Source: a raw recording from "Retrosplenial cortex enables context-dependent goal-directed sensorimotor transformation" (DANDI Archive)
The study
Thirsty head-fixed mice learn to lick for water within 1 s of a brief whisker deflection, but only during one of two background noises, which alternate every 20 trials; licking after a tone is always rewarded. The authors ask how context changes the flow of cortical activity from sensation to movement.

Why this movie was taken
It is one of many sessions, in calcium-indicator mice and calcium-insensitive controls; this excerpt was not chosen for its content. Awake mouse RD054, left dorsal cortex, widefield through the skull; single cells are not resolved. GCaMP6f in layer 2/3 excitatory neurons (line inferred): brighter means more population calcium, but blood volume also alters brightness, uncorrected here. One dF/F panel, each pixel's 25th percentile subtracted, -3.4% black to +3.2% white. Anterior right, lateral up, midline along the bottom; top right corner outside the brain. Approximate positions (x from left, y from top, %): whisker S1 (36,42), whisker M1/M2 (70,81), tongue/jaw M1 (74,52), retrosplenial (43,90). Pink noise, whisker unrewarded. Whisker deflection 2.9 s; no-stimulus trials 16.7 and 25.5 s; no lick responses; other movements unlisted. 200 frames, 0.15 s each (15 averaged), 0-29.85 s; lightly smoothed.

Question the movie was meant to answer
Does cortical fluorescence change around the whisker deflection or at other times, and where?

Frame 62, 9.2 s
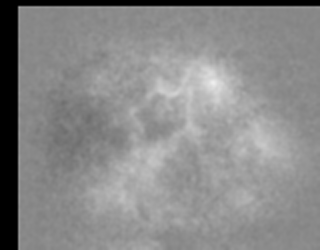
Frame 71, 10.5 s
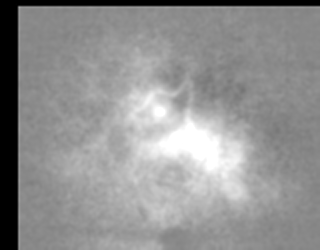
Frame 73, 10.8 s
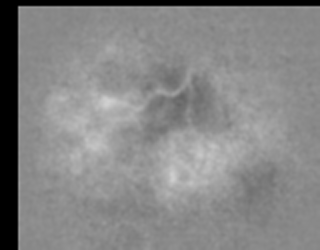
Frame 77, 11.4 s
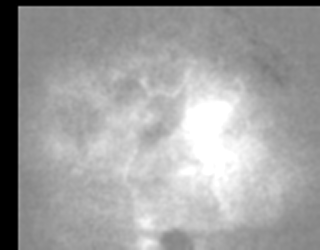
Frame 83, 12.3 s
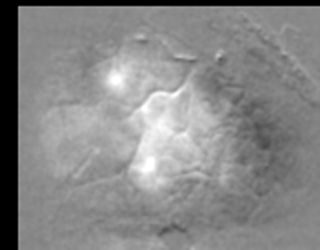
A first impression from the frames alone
The site that peaked near the deflection is at other times a hole inside surrounding activity. Seen: this site is a focal peak at 3.1 s, near the peak at 13.5 s, and a small focus at 19.5, 22.9 and 24.6 s. At 9.2-9.3 s, and more faintly at 10.5 s, about the same spot is a rounded low patch while cortex around it is raised, and at 17.0-17.2 s activity curves around it. The notes treat it only as a site that turns on. Inference: a discrete body-map module may be excluded or laterally inhibited when neighbouring modules fire. The later hole could include leftover absorption, because the deepest remnant at 15.3 s is here, but the 9-10.5 s holes come before that dip.

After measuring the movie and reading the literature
A cortical hotspot sometimes lags its busy neighbours
In one 30-second recording, a small patch of mouse cortex that flares on its own at some moments is at two other periods dimmer than its surroundings, but many other patches also switch this way and nothing here shows that its neighbours inhibit it.

The tests that would decide this claim, haemodynamic correction and session-wide averages tied to body movement, could not be run. What follows concerns one site in one 30-s excerpt, with two hole periods.

The patch is real. A focus at (180,166) stands 1.1% above its ring around 3 s, about 1.0% at 13.5-13.7 s (during visible image motion), and less at 22.5-23 s. The foci listed at 19.5 and 24.6 s are not at this site. The holes are real too: -0.32 at 9.3 s, -0.62 at 10.5 s and about -0.3 at 16.8-17.6 s, against quiet noise of 0.12, at nearly the same place in the better-defined frames, and still there when vessel pixels are dropped.

The proposed exclusion by active neighbours is not supported. The deficit is present in 7 of 7 frames from 8.1 to 9.0 s, before the ring rises above its baseline, when the site lies in a dark dip. Over the movie the centre gains on its ring when the ring brightens, beyond a time-shift null, the reverse of a standing suppression rule. At 10.5 s, the deepest hole, only the anterior-lateral side is bright; among tabulated frames 62-72 just one of 11 is fully enclosed.

One measurement favours the first reader. From 8 to 10.7 s the site's gain on its ring drops to 0.87, a value only 1.2% of patches fall below, so a fixed offset is not the whole story. In the second hole period gain is ordinary, 1.05. My median-filter split cannot resolve this.

The first reader's own refuting test mostly goes against it. On a non-overlapping grid 5 of 6 strong-peak patches also become holes, and in the other four GCaMP movies 23 of 36 do. But in one of those movies the overlap is no more than chance, and this site's hole is longer than in 96% of patches here. In the GFP movie 17% of patches have holes as long, so duration can arise without calcium. In the same mouse's other session the site shows peak and hole again, the hole unremarkable; none of four other mice reaches that depth.

The best account is a small module recruited in some events and less in others, with a slow deficit after a dip that may be partly blood. Cause and body part are untested. The excerpt's baseline subtraction can shift the zero line, so 'above baseline' in 25 of 25 hole frames is weak evidence, but it cannot create the swing.

I found nothing on this in the passages of the paper that I read. The nearest known result, suppression of orofacial cortex beside active areas with spike evidence, is far stronger; only an unexplained example remains here.

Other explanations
1) Mainly blood or post-activity dip, no separate neural event (about 25%). For: both hole periods follow dips at the site; CS and vessel brightness correlate at -0.59 in frames 54-72; in the calcium-insensitive GFP movie 17% of patches (133/781) have hole runs of 9 frames or more, against 3.8% here. Against: over the movie the vessel trace correlates only -0.10 to +0.32 with CS at the tested lags, and regressing it out leaves -0.27 of -0.34; vessel exclusion leaves the hole. A local vessel index is a poor substitute for a haemodynamic channel, which is not available.
2) Lateral inhibition between body-map modules (about 6%). For: peak and hole share a place; reduced gain in frames 54-72. Against: the deficit precedes the ring's rise, whole-movie coupling is positive, gain is normal in the second hole period, the surround is mostly one-sided.
3) Geometry of patchy activity alone (about 5%). For: 43/65 strong-peak patches on the overlapping grid (15 expected if independent) show both; equal or deeper holes sit elsewhere, -0.86 at (116,137) in frame 67 and -0.84 at (180,103) in frame 71. Against: in 2 of 5 GCaMP movies strong-peak patches hole little or no more than chance (other6 95 vs 95.5 expected; other2 94 vs 77), so it is no firm rule; the site's 9-frame run is in the top 3.8%, its gain drop in the lowest 1.2%.
4) Motion (about 2%): clear at 12.3-13.6 s, so it may shape the second peak; no embossing seen in the hole frames.

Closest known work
PMC8285666 (Esmaeili 2021; opened by keyword), the nearest: in a whisker task, orofacial cortex is transiently suppressed in hit trials of expert mice while other areas rise, seen in widefield and in firing. Same: one area low beside active ones. Different: orofacial, trial-averaged, stimulus-locked, spike-confirmed. Left as new: only an unexplained single-excerpt example at another site.
PMC3389675 (Sachdev 2012 review; opened by keyword): surround suppression in visual and barrel cortex, origin debated; here no controlled stimulus.
PMC12119086 (opened by keyword): patchy GFP signals from haemodynamic occlusion comparable in size to sensor signals; supports the blood rival; mostly two-photon.
PMC5328594 and PMC6814845 (abstracts only, not opened): spontaneous mesoscale motifs in mice; hole analysis unknown.

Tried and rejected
Could not be run: haemodynamic correction, event-triggered averages over the session, limb/trunk movement alignment. Whole-movie surround suppression: came out opposite in sign. Vessel mesh as whole cause: not supported, though the proxy is weak. 3-s median split: inconclusive by construction. Peak evoked by the deflection: not supported (already in the 2.85-3.0 s frame straddling 2.9 s, absent at 2.9 s in the same-mouse movie), but 0.15 s frames cannot exclude it. General rule that peak sites at frames 20-22 become holes at 61-72: map correlation only -0.18. Projection/averaging: a single camera view, no projection; the 15-frame average could blend fast sequences into one frame. The per-pixel 25th-percentile subtraction adds a fixed offset to CS, so it can shift the zero line but cannot make CS swing from +1.15 to -0.62. Scatter and 0.8-px smoothing raise centre-ring correlation.

